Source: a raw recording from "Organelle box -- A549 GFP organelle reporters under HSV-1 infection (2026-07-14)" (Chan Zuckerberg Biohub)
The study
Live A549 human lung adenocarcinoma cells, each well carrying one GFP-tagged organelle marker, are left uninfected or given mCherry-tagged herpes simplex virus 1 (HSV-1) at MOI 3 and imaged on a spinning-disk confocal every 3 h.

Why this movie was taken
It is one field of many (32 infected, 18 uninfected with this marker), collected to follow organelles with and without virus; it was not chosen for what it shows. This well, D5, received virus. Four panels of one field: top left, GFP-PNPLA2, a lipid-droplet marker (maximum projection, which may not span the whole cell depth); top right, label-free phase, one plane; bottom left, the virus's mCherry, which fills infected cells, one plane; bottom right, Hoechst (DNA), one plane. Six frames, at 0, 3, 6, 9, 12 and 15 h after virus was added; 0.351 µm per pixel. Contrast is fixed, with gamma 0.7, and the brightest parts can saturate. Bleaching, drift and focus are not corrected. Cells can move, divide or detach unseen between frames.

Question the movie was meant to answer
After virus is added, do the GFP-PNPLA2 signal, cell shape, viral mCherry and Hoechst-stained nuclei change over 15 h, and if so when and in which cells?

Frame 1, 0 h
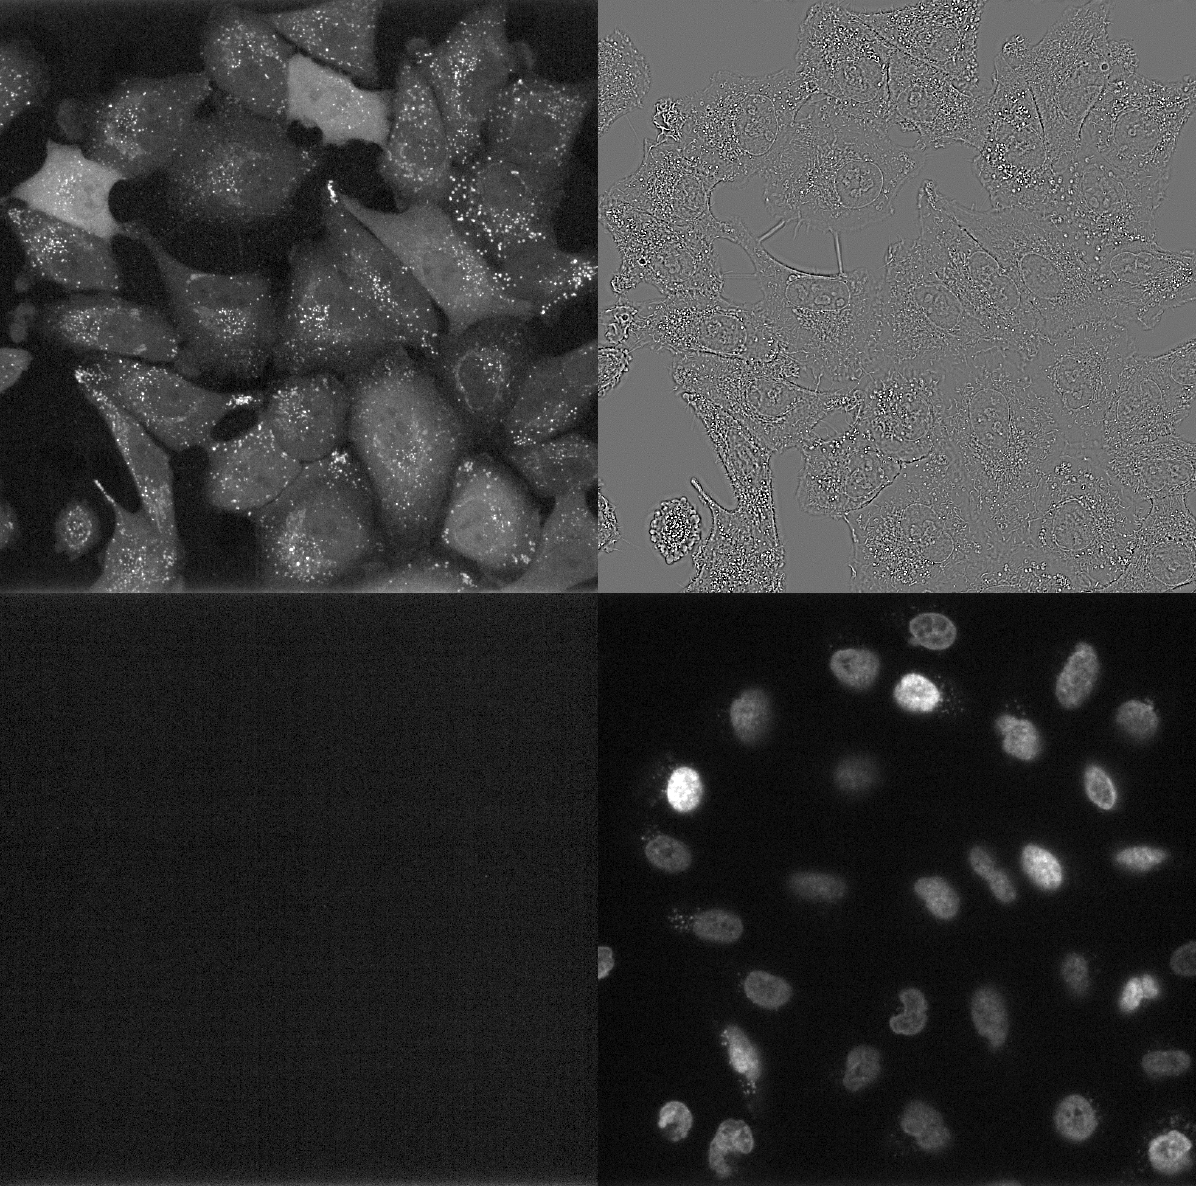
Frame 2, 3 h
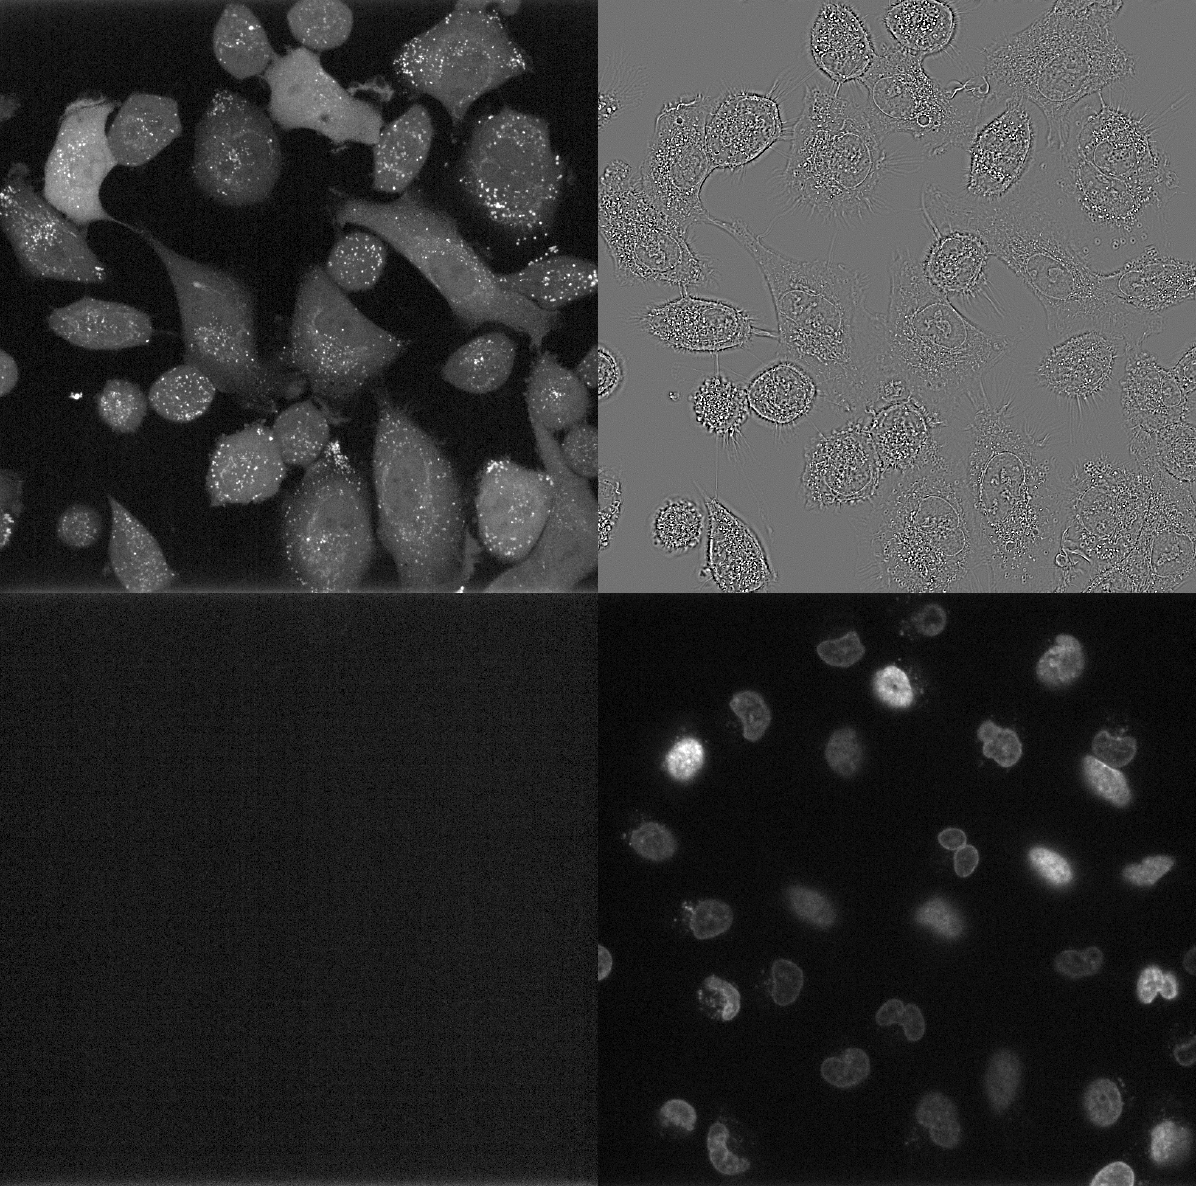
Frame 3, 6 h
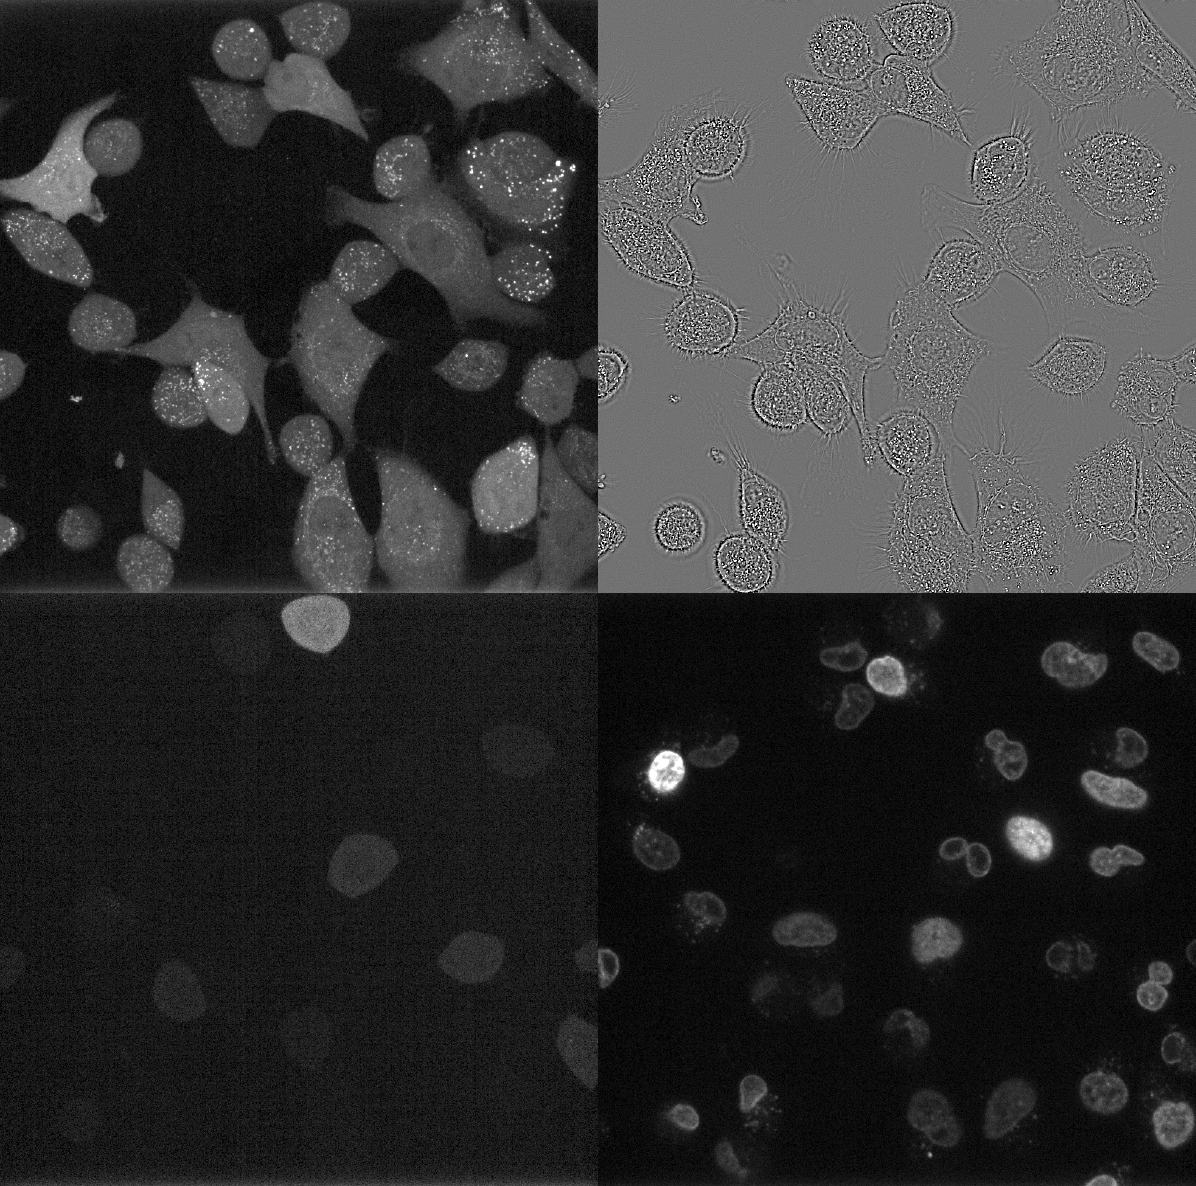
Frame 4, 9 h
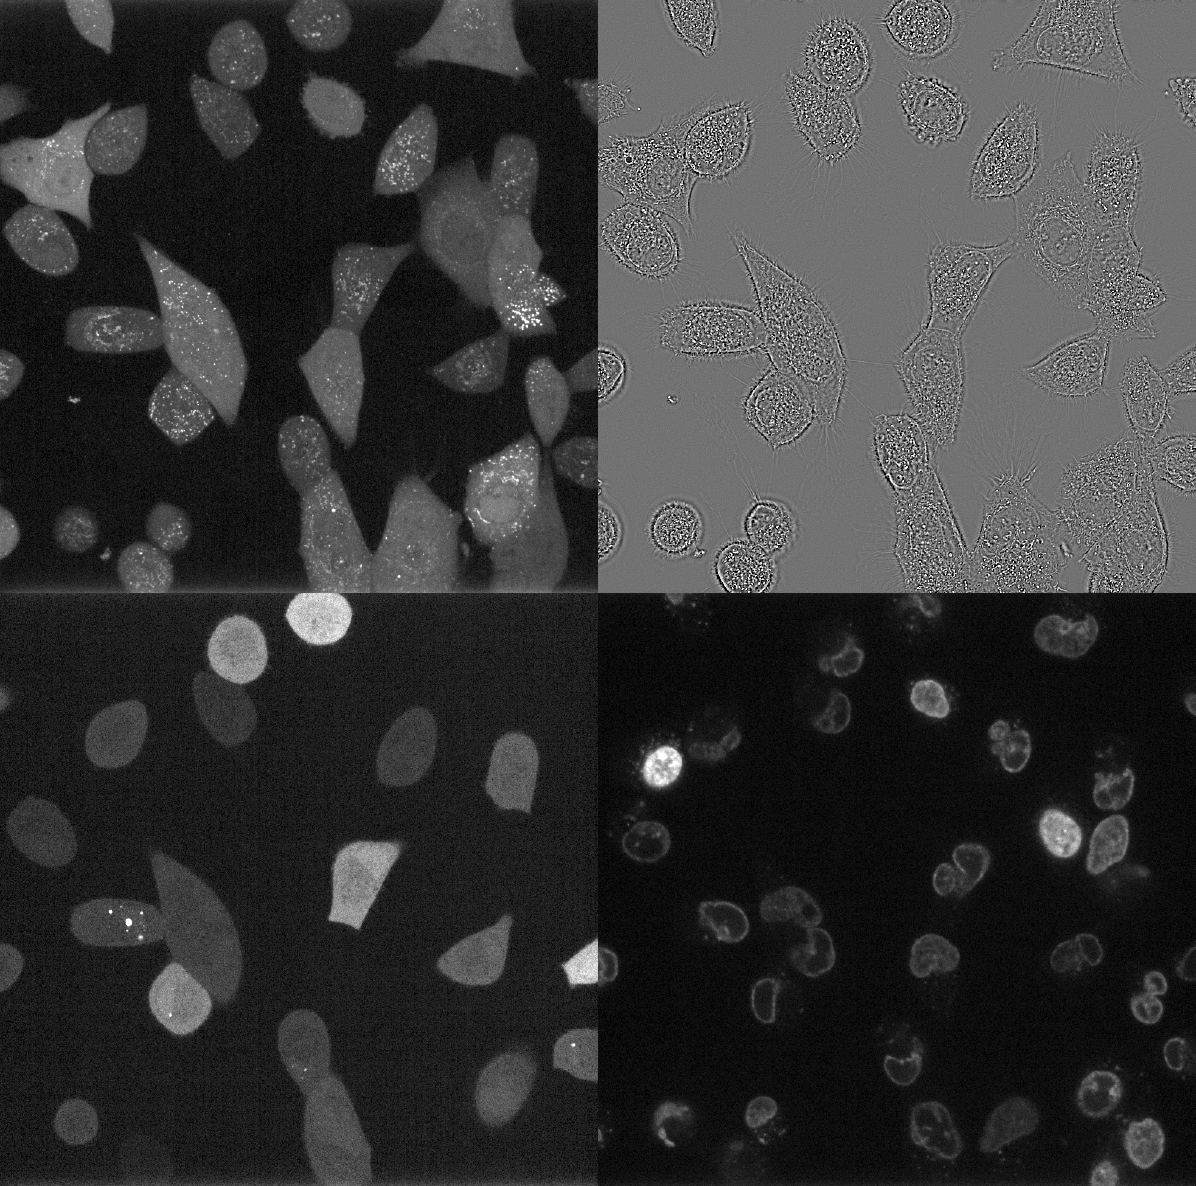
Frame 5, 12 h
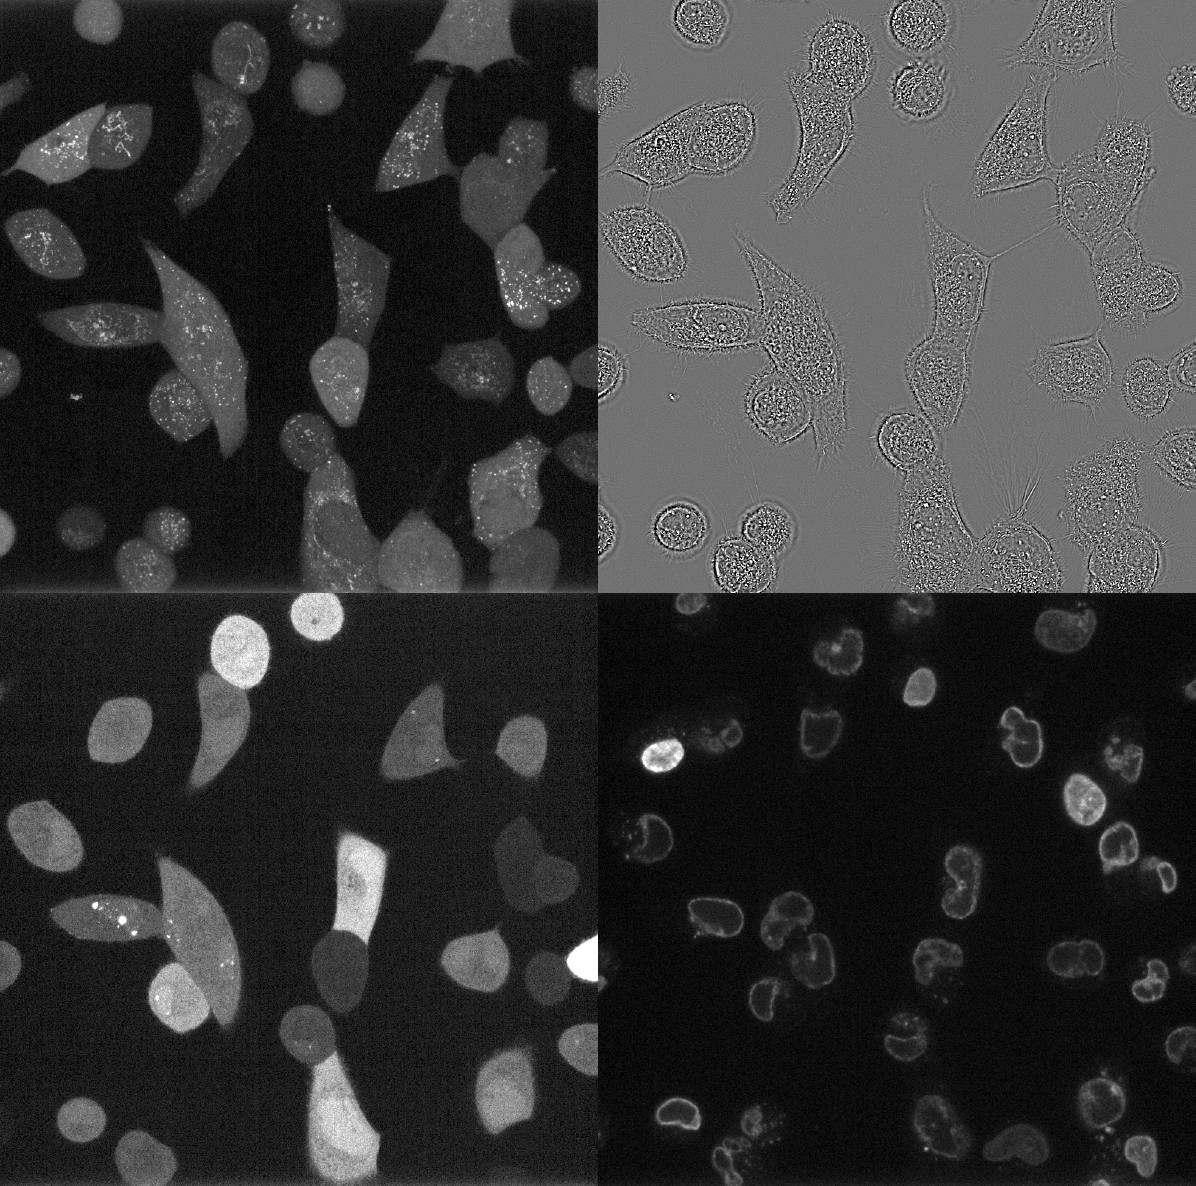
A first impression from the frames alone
Probable cell-cell fusion between two cells with no visible viral mCherry beforehand. The frames show two overlapping, mCherry-negative cells at 6 h. At 9 h one large elongated body with two nuclei stands in their place, with even diffuse PNPLA2 at an intermediate level and weak, even mCherry. HSV-1 gB is known to drive fusion, usually once viral glycoproteins are made. The unusual point is timing: if this is fusion, it happened before or just as the reporter became visible. It may mean glycoproteins act while mCherry is below detection, or that inoculum virions helped. Complete overlap or loss of one cell is the main alternative.

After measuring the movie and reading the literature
Infected cells fuse, once before reporter appears
In herpes-infected lung cells, four groups of neighbouring cells appeared to merge into single cells with several nuclei, and in one of the four the merged cell still showed no sign of the virus's red reporter, although one of its nuclei already looked infected.

First, what is missing. There is no membrane marker, no block of viral fusion and no frame between 6 and 9 h. Fusion is inferred from shape and mixing, and cause and exact order are untested.

What the first reader saw is there. At 6 h a spread cell and a brighter rounded cell lie beside a third, mCherry-positive cell. At 9 h the first two are replaced by one long body with two nuclei. Four bodies become three; four nuclei remain. Diffuse GFP of 170 and 292 becomes 245. mCherry is even along the body (+35 to +40), while the touching third cell stays distinct at +100. The body persists to 15 h. GFP is uneven at 9 h (313/263) and equal by 12 h. A maximum projection could mimic merged GFP, but not the single-plane mCherry or the lasting phase outline. Fusion is about 90% likely.

The timing claim must be narrowed. Both partners were below detection at 6 h, the rounded one near the limit (+1.6 against 2.1), but the merged body is already positive when first seen. Across four infected fields I counted four clear merges. All partners were negative at the frame before in 2 of 4. In the other two, one partner was already faintly positive (+3.3 and +3.2). The merged body was still negative in 1 of 4: in D5_3, three bodies holding four nuclei at 9 h are one body at 12 h, mCherry -0.4 to +1.3 against a null limit of 1.85, turning positive at 15 h. Even there one partner's nucleus was rimmed beforehand (1.48; uninfected 99th percentile 1.11-1.15), so it was probably infected. In the main pair neither nucleus passed that limit.

The likeliest cause is newly made viral glycoproteins in a partner whose reporter is dim or late. Input virions are less likely, since known fusion of that kind appears at 30-45 min to 3 h, but the strain is not stated. Virus-independent merging is not excluded: of two uninfected movies, B5_4 shows two ambiguous merges in flat cells, one probably re-joined sisters. No rate was compared.

HSV-1 fusion is well known. PMC1779275 is nearest: fusion without viral protein synthesis, in another cell type with a syncytial strain. What is left is one reporter-negative merge in A549, a small new case of a known kind, and a caution against taking a dark reporter to mean no infection.

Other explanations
1. Overlap without fusion (about 7%, main pair). For: GFP is a maximum projection, 3 h gaps, GFP not fully even at 9 h. Against: even mCherry in a single plane, one phase outline to 15 h, sharp step at Q.
2. One cell lost, the other binucleate (about 3%). Against: nuclei seen in two bodies at 6 h, total still four, GFP differed 1.7-fold.
3. Virus-independent merging as the cause (about 15%). For: uninfected B5_4 has two bright cells, probably sisters, that become a binucleate sheet, and a boundary that fades as GFP goes from 321/244 to 266/244. GFP boundary loss is therefore not specific. Also for: no chromatin sign of infection in the main pair at 6 h. Against: controls lack compact merges with gathered, rimmed nuclei; only two were opened.
4. Fusion by input virions (about 15%). Known with strain ANG path at 30-45 min to 3 h. Merges here fall at 6-12 h, which argues against it; the strain is not stated, so it stays open.
5. Reporter came first within the 3 h gap. Cannot be excluded in 3 of 4 merges, including the main pair; excluded at this detection limit only in D5_3 group B.
6. Display artefact: values are unsaturated and tested against clean background and uninfected cells.

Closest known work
Nearest: PMC1779275 (opened in passages). Same: fusion can precede viral protein expression. Differs: syncytial strain ANG path, CHO-nectin-2 cells, fusion by 3 h from input virions with protein synthesis blocked. Left as new: a single merge in A549 at 9-12 h that is still reporter-negative.
PMC5962101 (opened in passages): HSV-1 syncytia in Vero at 12-18 h, fixed, with drug or syn mutants; says fusion rarely occurs in HSV-1 infections. No reporter timing in the passages read.
PMC10892784 (opened in passages): ANG gB enhances virus-free cell fusion; no infection time-lapse.
PMC8472851 (opened in passages): review of gB/gD/gH-gL/gK fusion; gives mechanism, not timing.
PMC7326776 (opened in passages): single-cell ICP4-YFP time-lapse; no passage on fusion matched.
PMC3698045 (opened): HSV-1 GFP-UL46 in A549; no syncytium words matched.
PMC10675736 and PMC13556964: abstracts only, on syncytium assays and syncytium-forming HSV-1.

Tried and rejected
- My first mCherry null included glare from bright cells and was too wide. I had called all partners in D5_3 group A negative. The clean null shows one was faintly positive (+3.3), so that event no longer supports 'before mCherry'.
- GFP sums are not conserved (S+P 1516k, M 2026k). A maximum projection is not additive; not used.
- GFP boundary loss alone: rejected, as control B5_4 shows it in flat cells. A control point at frame 3 (value 38) fell off the cell and was ignored.
- C5_6 long cell: a bright binucleate and a dim neighbour become one dim two-nucleus body; a cell may have left; not counted.
- C5_3 cell at (115,110): both bodies negative at 3 h (+1.3, -1.1), one positive body at 6 h (+14.8); probable only, not among the four.
- Automated rim/core joins touching nuclei in places (M at 9 h, D5_3 at 15 h); not used.
- Local nulls at 15 h for group B are unusable because the body itself passes the positive threshold.

